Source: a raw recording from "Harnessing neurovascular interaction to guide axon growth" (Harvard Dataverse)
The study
The authors grow microvessels from human brain endothelial cells (hCMEC/D3, unlabelled) and GFP-labelled human brain vascular pericytes in collagen/hyaluronan hydrogels inside microfluidic devices, for use in spinal cord repair. No neurons or axons are described in this assay.

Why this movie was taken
It is one of many raw recordings of the barrier assay, in which 4-kDa FITC-dextran is perfused through the gel, outside the vessels, with or without thrombin, while several stage positions are imaged. From its file name, this is a high-hyaluronan gel grown without flow, with no thrombin named; cells and dye are inferred from the paper. Culture is day 5 per the paper; pump rate and perfusion onset are unrecorded. Grey is 488 nm fluorescence: GFP (bright cells) and dextran (diffuse) share one channel; places without dye or GFP look dark. It is a single confocal plane, 39 frames, 92.7 s apart, 0 to 58.7 min, 0.82 µm/pixel, smoothed and shrunk, with one fixed contrast (gamma 0.7). Brightness is not comparable between movies. It is not registered, so gel or focus drift can move cells or take them out of the plane. The field need not contain a lumen.

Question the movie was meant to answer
How does dextran fluorescence outside and inside any microvessel change over time during perfusion?

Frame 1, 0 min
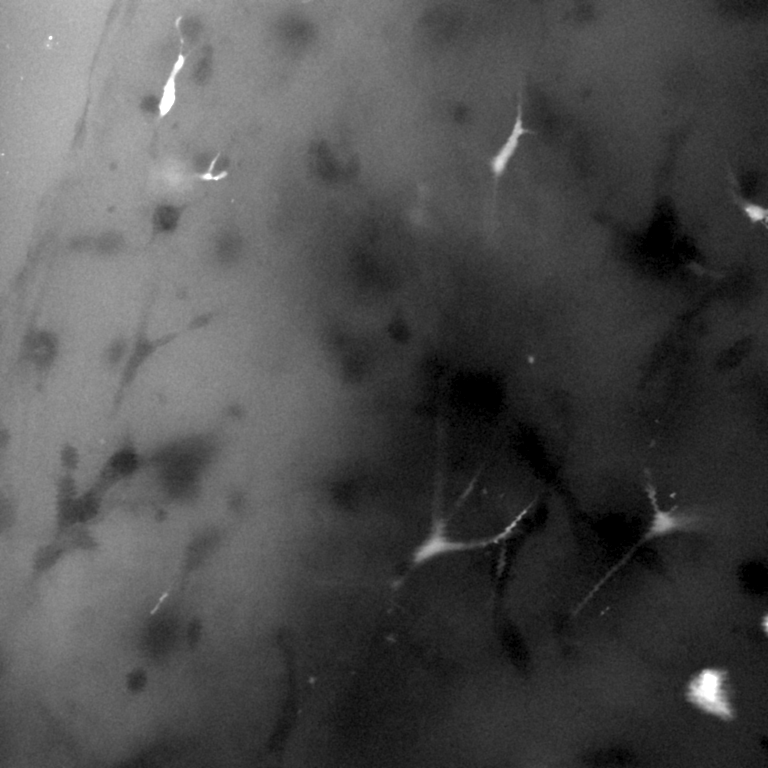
This gel holds two human brain cell types: unlabelled endothelial cells, which can link into cords and hollow them into tubes, and GFP-labelled pericytes, which in brain capillaries lie along the endothelium and help stabilise its barrier. Small 4-kDa dextran should move readily through the water-filled collagen/hyaluronan mesh but cannot readily cross intact cell membranes. It can enter a sealed lumen only between or through endothelial cells, so the assay asks whether any enclosed space stays dark while the surrounding gel fills.

Dextran already appears to occupy part of the gel, with one side much brighter than the other. This probably reflects entry from the brighter side, though uneven illumination could contribute and one frame cannot show direction. Cells that exclude dye stand out as dark spindles, branched bodies and short cords, probably mostly endothelial, although pericytes with little GFP would look similar. Several pericytes are spread and extend long, thin processes; in the close-up, one process runs up to a dark cord, suggesting contact that a single plane cannot prove. A compact, very bright GFP-positive body may be a rounded pericyte or debris. I see no clear wall-bounded lumen: the dark cords could be solid cells or dye-free tubes, so barrier function cannot yet be judged.

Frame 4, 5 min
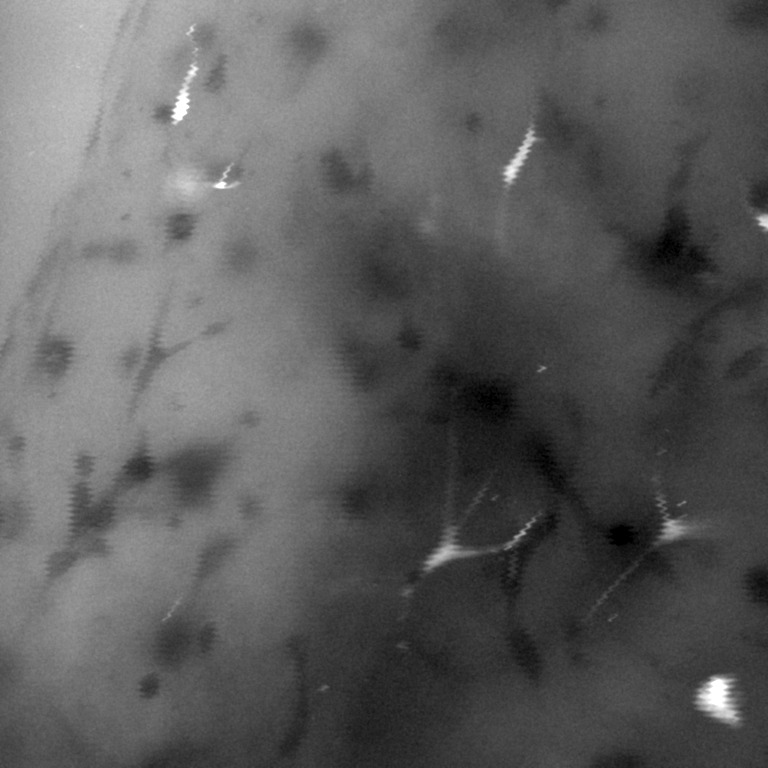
Dextran is filling the dye-poor part of the gel. The matrix around the pericytes and dark cords on the dimmer side brightens step by step, nearly doubling in 5 min, while the already bright gel gains only about 14% and the region beyond it even less, so the difference across the gel shrinks. This strengthens the idea that dye enters from the brighter side, since fixed uneven illumination would not even out this way; diffusion, perhaps helped by slow flow, would explain it.

Next to the branched pericyte, a broad dark patch shrinks step by step over these 5 min to a compact dark core. Dextran has probably entered the matrix around a cell that excludes it; at 0 min the darkest gel also sits at the bottom of the brightness scale, which makes the patch look wider than the cell. The core could be a cell body or a tube cut across; no wall is resolved. The neighbouring cords stay darker than the gel, but solid cells would too, so this does not yet show a barrier. The pericytes keep their shapes, and everything shifts together, indicating drift rather than migration.

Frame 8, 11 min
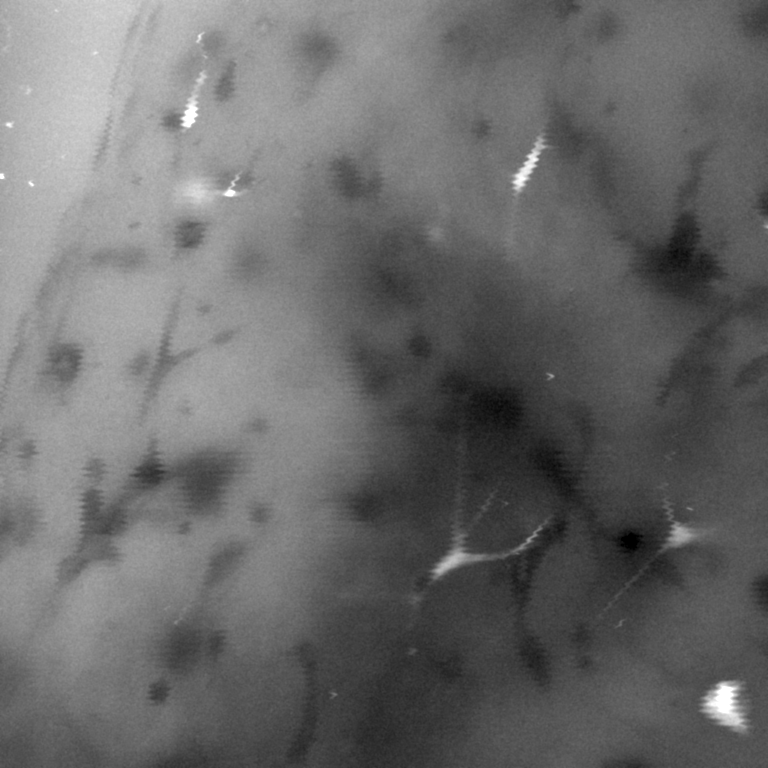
Dextran is still soaking steadily into the dimmer matrix. The gel around the pericytes and dark cords gains roughly another 40% between 5 and 11 min, more slowly than in the first minutes, as a shrinking concentration difference would make it. In the brightest region, beyond the oblique streaks, small particles change position between frames while the cells hold their arrangement. That region is therefore probably dye-filled fluid beside the gel, which would make it the source. It also brightens by about a tenth, so the supply of dye seems still to be rising.

The compact core remains much darker than its surroundings, as a dye-excluding cell or an enclosed space would. The cord below the branched pericyte shows a pale stripe between two dark edges, so it is not a new opening: it was there at 0 min, when it outshone the gel on both sides. Since then its own signal has barely changed while the gel has more than doubled and overtaken it. GFP in a thin pericyte process lying along the cord explains this better than a lumen filling with dextran. The pericytes keep their branches and contacts, with no visible remodelling beyond shared drift.

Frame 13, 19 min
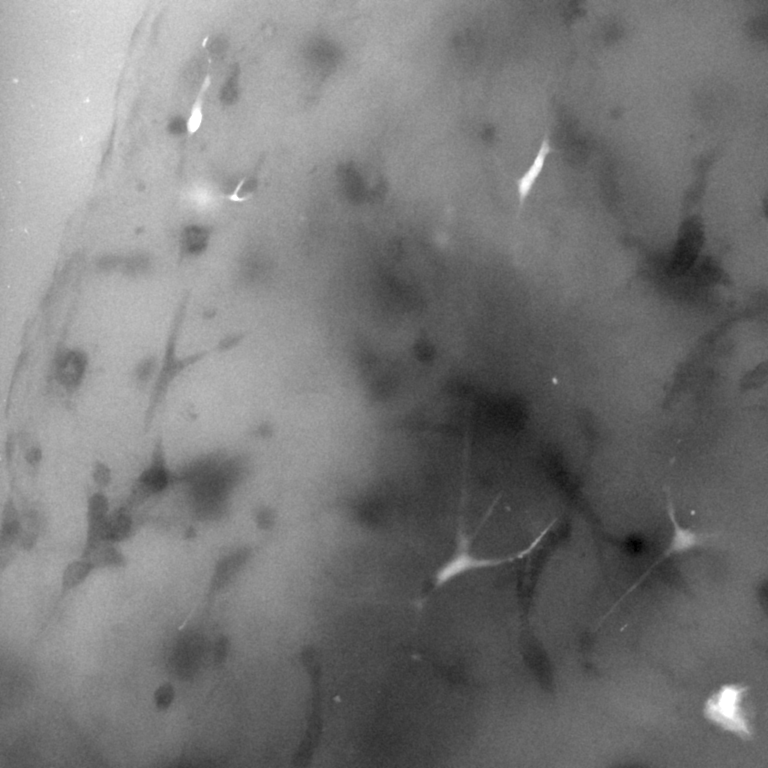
Dextran is still filling the matrix on both sides. Between 11 and 19 min the gel around the far pericytes and cords brightens by about a third and the gel nearer the probable source by 13–16%, while the fluid beyond the edge gains less. This is continued, gradually slowing entry, not yet a late plateau.

The cells keep their arrangement, and the sharper view, due mostly to less scan jitter, shows more of it. The branched dark cluster on the dye-rich side resolves into several rounded bodies joined end to end, as expected of a multicellular, probably endothelial, cord. A fine dark strand links the compact core to the neighbouring oblique cord, favouring a cell body with a process over an isolated tube cut across.

Near the gel edge, a dark ring keeps a paler centre throughout. It could be a small lumen, a vacuole or cells around gel; because the centre was already pale and keeps pace with the gel outside, it records no leak. The stripe below the branched pericyte also persists but is now dimmer than the gel beside it, as a weak GFP process in a filling gel would become. The pericytes retain their processes and shift mainly with the shared drift.

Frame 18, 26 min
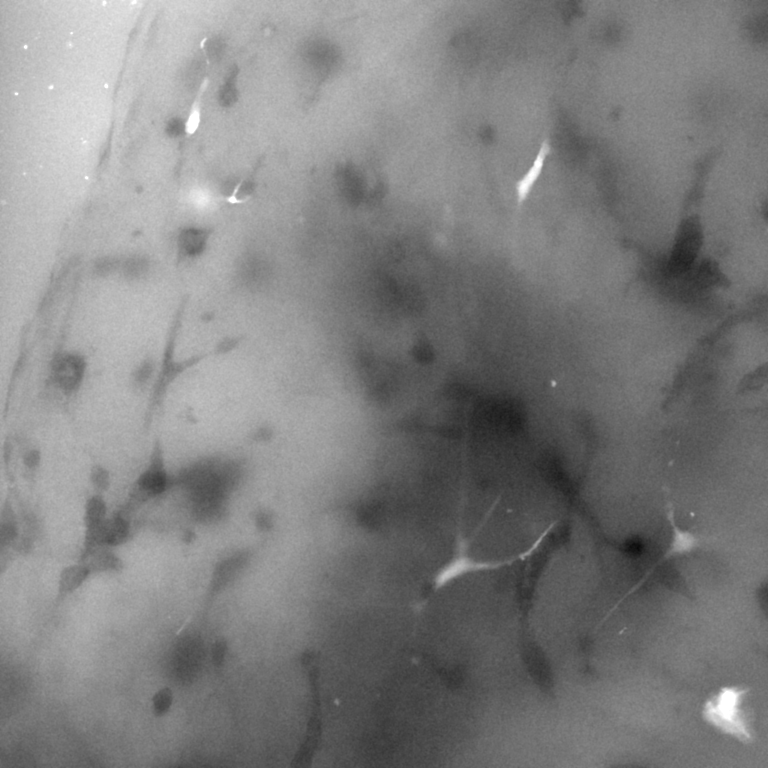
Dextran entry is slowing but has not stopped. Over these 7 min the gel around the far cords brightens by nearly a fifth and the gel nearer the fluid by about 7–10%, so dye is still moving down a concentration difference. The broad shadow around the branched pericyte brightens too, yet persists and centres on blurred dark masses. In water, 4-kDa dextran diffuses at roughly 150 µm²/s (PMC3821608), enough to spread a few hundred micrometres in tens of minutes. Some of this shadow is therefore probably dye-excluding cells just out of focus rather than unfilled matrix, though slow filling or uneven illumination could add to it.

Particles keep changing position beyond the gel edge, supporting mobile fluid there. The branched pericyte keeps its shape and position. Its upright process looks fainter and a pointed dark cell below its neighbour stands out more, but the process gives as much extra light as before; the gel behind both has brightened, so neither retraction nor growth is needed. The dark ring's pale centre only keeps pace with the surrounding gel, so it shows no dye crossing an endothelial wall.

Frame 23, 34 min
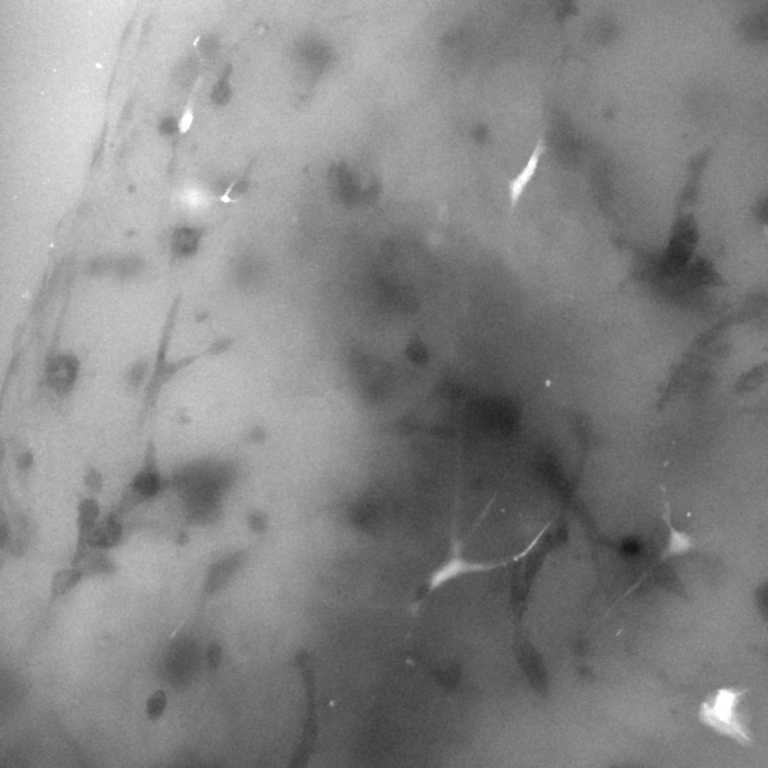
Dextran is still entering slowly: over these 8 min the gel around the far cords brightens by a further 12–14%, while the gel nearest the fluid gains about 5% and is close to levelling off. Nearer gel finishing first is what a source at that edge predicts. The broad shadow around the branched pericyte brightens about as much as the gel beside it and keeps its outline, which fits dye-excluding cells above or below the plane, or fixed uneven illumination, better than a front still crossing it.

Several dark cells now look less uniform. Rounded bodies in the cord on the dye-rich side, and an isolated oval cell below it, begin to show paler, mottled interiors within darker rims. A small focus shift probably accounts for much of this by resolving cell structure; slow dextran uptake by endocytosis or through damaged membranes is possible, but unproven. The compact core stays strongly dark, so dye has not entered every cell or enclosed space.

The pericytes keep their positions relative to the cords. Near the gel edge, the slender pericyte's neck dims while a hazy GFP-bright body beside the small pericyte brightens, the opposite changes a shift in depth would give. The ring's centre still does not brighten relative to the gel, so there is no measurable leak into a lumen.

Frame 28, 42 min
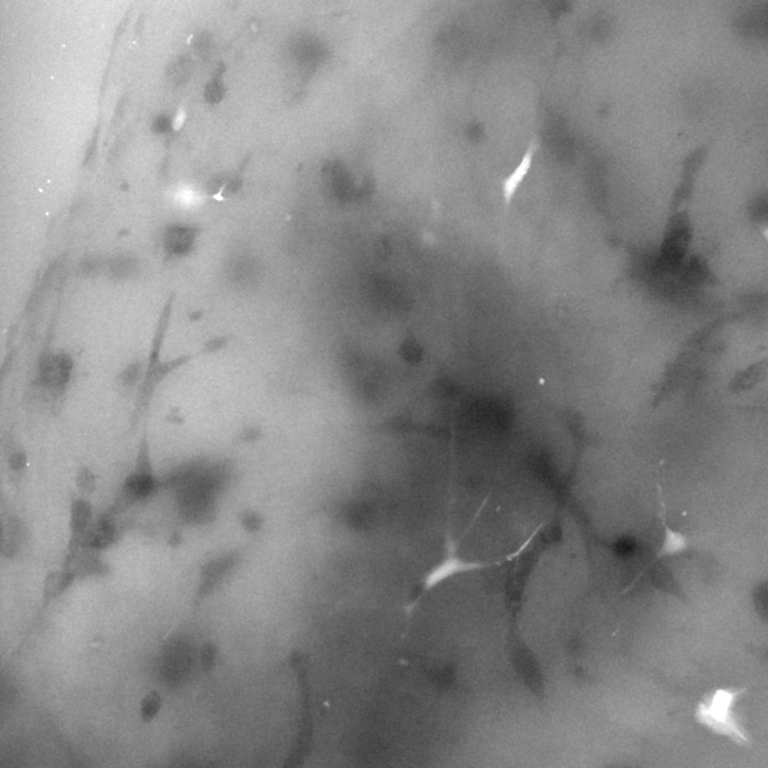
Dextran filling is nearly complete on the side by the fluid, where the gel gains only about 2–4% in 8 min, but the far gel still brightens by 7–8%. The last of the concentration difference is therefore still closing deep in the gel. The broad shadow around the branched pericyte keeps the same brightness relative to the nearby gel.

The cells' apparent changes probably come from the plane shifting slightly in depth. The slender pericyte near the gel edge loses its thin upper process and looks like a short oval, and the right-hand pericyte's lower process shortens. Meanwhile the hazy body beside the small pericyte brightens and sharpens, and the branched pericyte's cell body grows brighter. The compact, very bright GFP-positive body now shows two pointed arms, favouring a pericyte over debris. Real retraction is possible, but such opposite changes argue for depth. The bodies in the dye-rich cord blur together; the tapered process from its end body looks more distinct and points toward the tail of the branched dark cell above, as it already did at 19 min, suggesting that they belong to one cord.

The dark ring's centre is now mottled and less distinctly pale, so its earlier clear centre is weaker evidence for a lumen. The compact core remains dark, but no resolved wall or progressive filling reveals barrier function.

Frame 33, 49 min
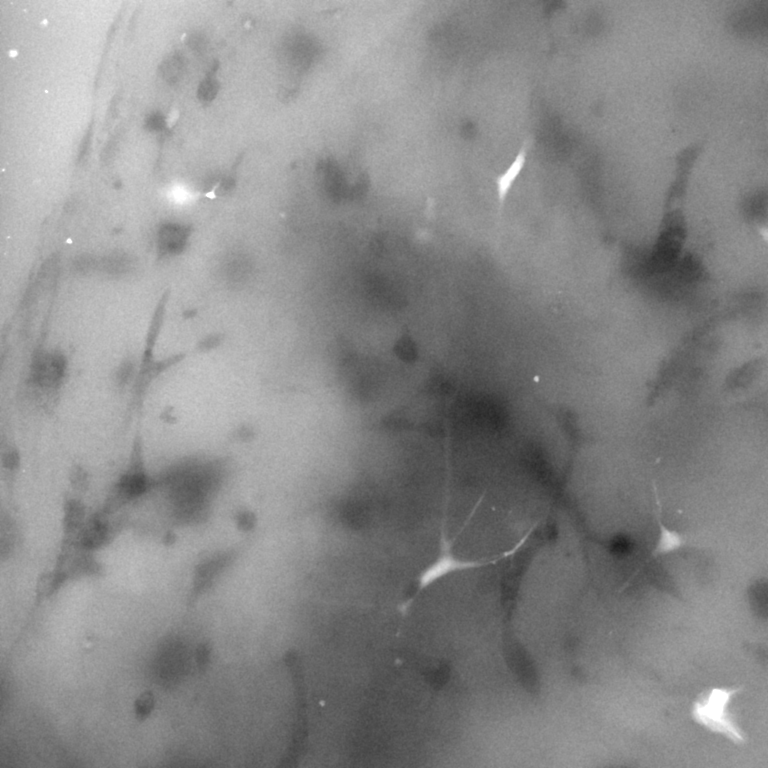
The last dextran is reaching the far gel, which brightens by another 5–7% in 7 min, while the gel beside the fluid has stopped changing. The broad shadow near the branched pericyte keeps almost the same brightness relative to the nearby gel. Particles still change position in the probable dye-filled fluid beyond the gel edge.

The GFP cells change in opposite directions. The slender pericyte near the edge fades further to a dim oval, and the spindle pericyte stays bright but keeps only a faint stub of the lower tail it had at 0 min. Over the same minutes the hazy body beside the small pericyte becomes intensely bright and the branched pericyte's cell body gains signal. The small dark cell below the branched pericyte also gains a crisper outline. Such changes fit cells passing through a slightly shifting plane; GFP loss from one damaged cell is possible but less likely. The branched pericyte keeps all its processes, including the one reaching the cord, so there is no clear remodelling.

The compact core remains the darkest small body, showing continued dye exclusion, probably by an intact cell. No enclosed space fills progressively, so endothelial permeability remains untested here.

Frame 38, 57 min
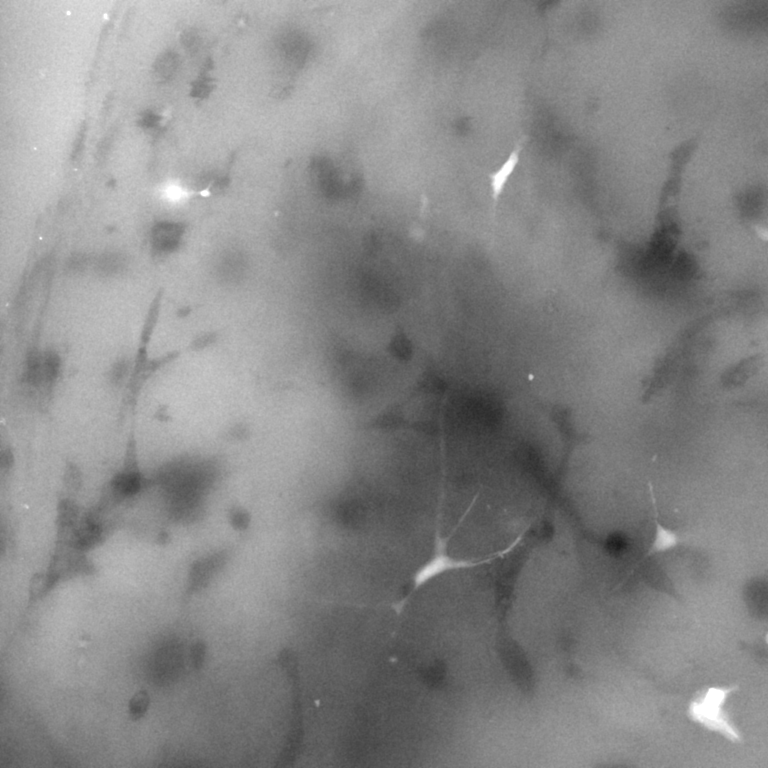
The dextran distribution is now steady. Between 49 and 57 min neither the far nor the near gel changes by more than about 1%, the shadow and dark cords keep nearly the same relative brightness, and particles still change position beyond the gel edge. The far matrix therefore stopped filling only at about 46–49 min, and any remaining net entry is too slow to see.

On the dye-rich side, a Y-shaped dark cell, probably endothelial, keeps both branches, and a tapered process from the cord's end body still points up to its base. This alignment suggests a cord lengthened by cells joining end to end, but nothing visibly hollows here. A faint side process of the branched pericyte shows more clearly, yet it was already traceable at 49 min, and its cell body also brightens, so this is probably focus rather than outgrowth.

The compact core still excludes dye and its edge is unchanged. With no resolved lumen, this field describes dextran outside the cells but gives no measure of endothelial permeability.

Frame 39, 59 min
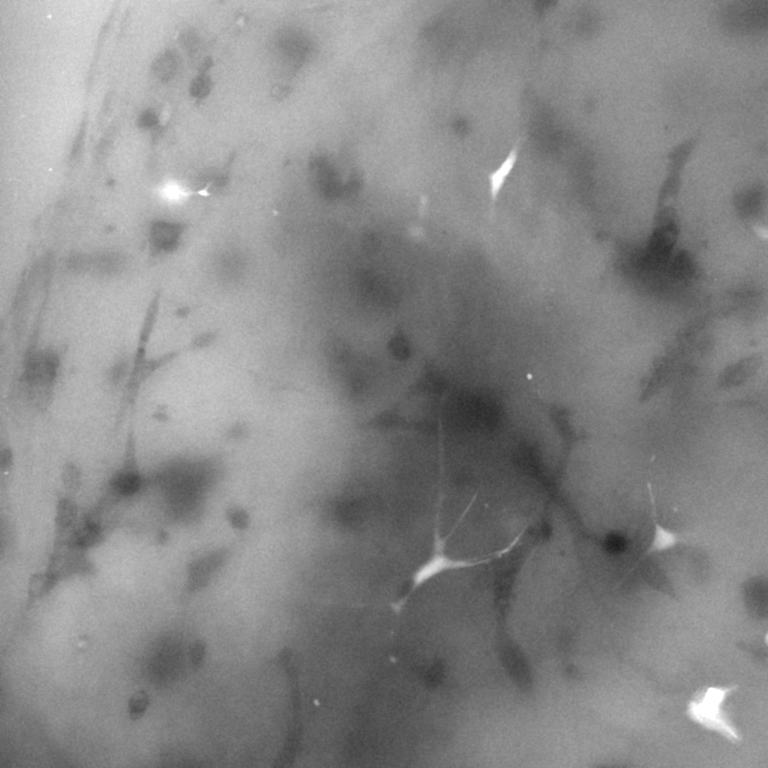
The system does not visibly change over this last minute and a half. The matrix and the broad shadow keep their relative brightness, so dextran is still steady. The pericytes keep their processes and shift only slightly with the dark cells, as drift would produce.

The compact core keeps the same dark centre and the same edge. It therefore still excludes dextran after nearly an hour, as an intact cell should.

Farther into the gel, an upright dark process, probably endothelial, rises from a broad, lobed dark base, suggesting several cells clustered together; the lobes were already visible at 19 min. A pale spot where the process meets the base, present since at least 42 min, has no dark rim all round it. In collagen gels, endothelial cells elsewhere form lumens by fusing intracellular vacuoles (PMC7307772), but this spot could equally be a gap between two cells, thin cytoplasm or overlying gel. With no resolved, wall-bounded lumen, the barrier remains untested.

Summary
Dextran spreads through the water-filled collagen/hyaluronan matrix while intact cell membranes keep it out. It probably enters from the dye-filled fluid beyond the gel edge: at 0 min the matrix is much brighter on that side, and the far side then catches up. Filling is fastest in the first 11 min but lasts much longer: the far gel reaches about 40% of its total rise at 11 min, 70–75% at 26 min and a plateau only at about 46–49 min. Gel near the edge reaches its half-rise at about 12 min and gel about 470 µm farther in at about 17 min. This lag fits entry from the edge, but it is short, and the fluid itself brightens by about a quarter. A rising supply, entry from other faces or slow flow may therefore contribute besides diffusion. Two other fields of the same gel series level off over a similar time. The shadow around the branched pericyte lightens but never disappears, probably because dye-excluding cells lie there, although uneven illumination may contribute.

The dark cells, probably mostly endothelial, form short cords and branched spindles, and the compact core still excludes dye at 59 min. The branched pericyte keeps its processes. Fading of the slender pericyte and brightening or sharpening of other cells mostly fit drift in depth, so I see no convincing remodelling.

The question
The movie answers the question partly. Outside cells, dextran fluorescence rises throughout the first 46–49 min at a falling rate, and changes little between 49 and 59 min. The proportional rise is greatest far from the gel edge, where the matrix started darkest: its brightness relative to the nearer gel triples, from about 0.2 to 0.64. Perfusion onset is unknown, and dye was already present at 0 min, so the start of filling is missing.

Inside vessels, the movie gives no answer. No frame resolves a lumen enclosed by a wall. The dark cords could be solid cells. The pale stripe outshines the gel at 0 min, then the gel overtakes it, so it is probably GFP in a pericyte process. The ring near the gel edge never brightens relative to the gel. Persistent darkness shows dye exclusion, not a tested endothelial barrier.

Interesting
1. The branched pericyte keeps one process against a dark cord from 0 to 59 min, and the GFP-like stripe seen early within that cord suggests a second process running along it. This could be stable pericyte–endothelial contact; brain endothelial cells bind pericytes through N-cadherin (PMC12255523). Confidence is moderate for proximity and low for adhesion. A z-stack with CD31 and N-cadherin staining would test it.

2. Dark cells differ: an oval cell on the dye-rich side, nearly uniform at 0 min, begins to look mottled at 34 min and clearly is by 42–59 min, while the compact core stays dark. The oval cell may be taking up dextran or have damaged membranes, but focus is at least as likely. Confidence is low. A viability dye, a differently coloured dextran and cooling to block endocytosis would separate these.

3. A hazy body beside the small pericyte near the gel edge brightens from the start and is intensely bright by 46 min, while the slender pericyte fades. The branched pericyte's cell body also brightens and the spindle pericyte dims a little, so neither bleaching nor a change in illumination explains all of this. It is probably a rounded pericyte entering focus, though dextran accumulation is possible in the shared channel. Confidence in focus is moderate. Repeated z-stacks with red-labelled pericytes would decide.

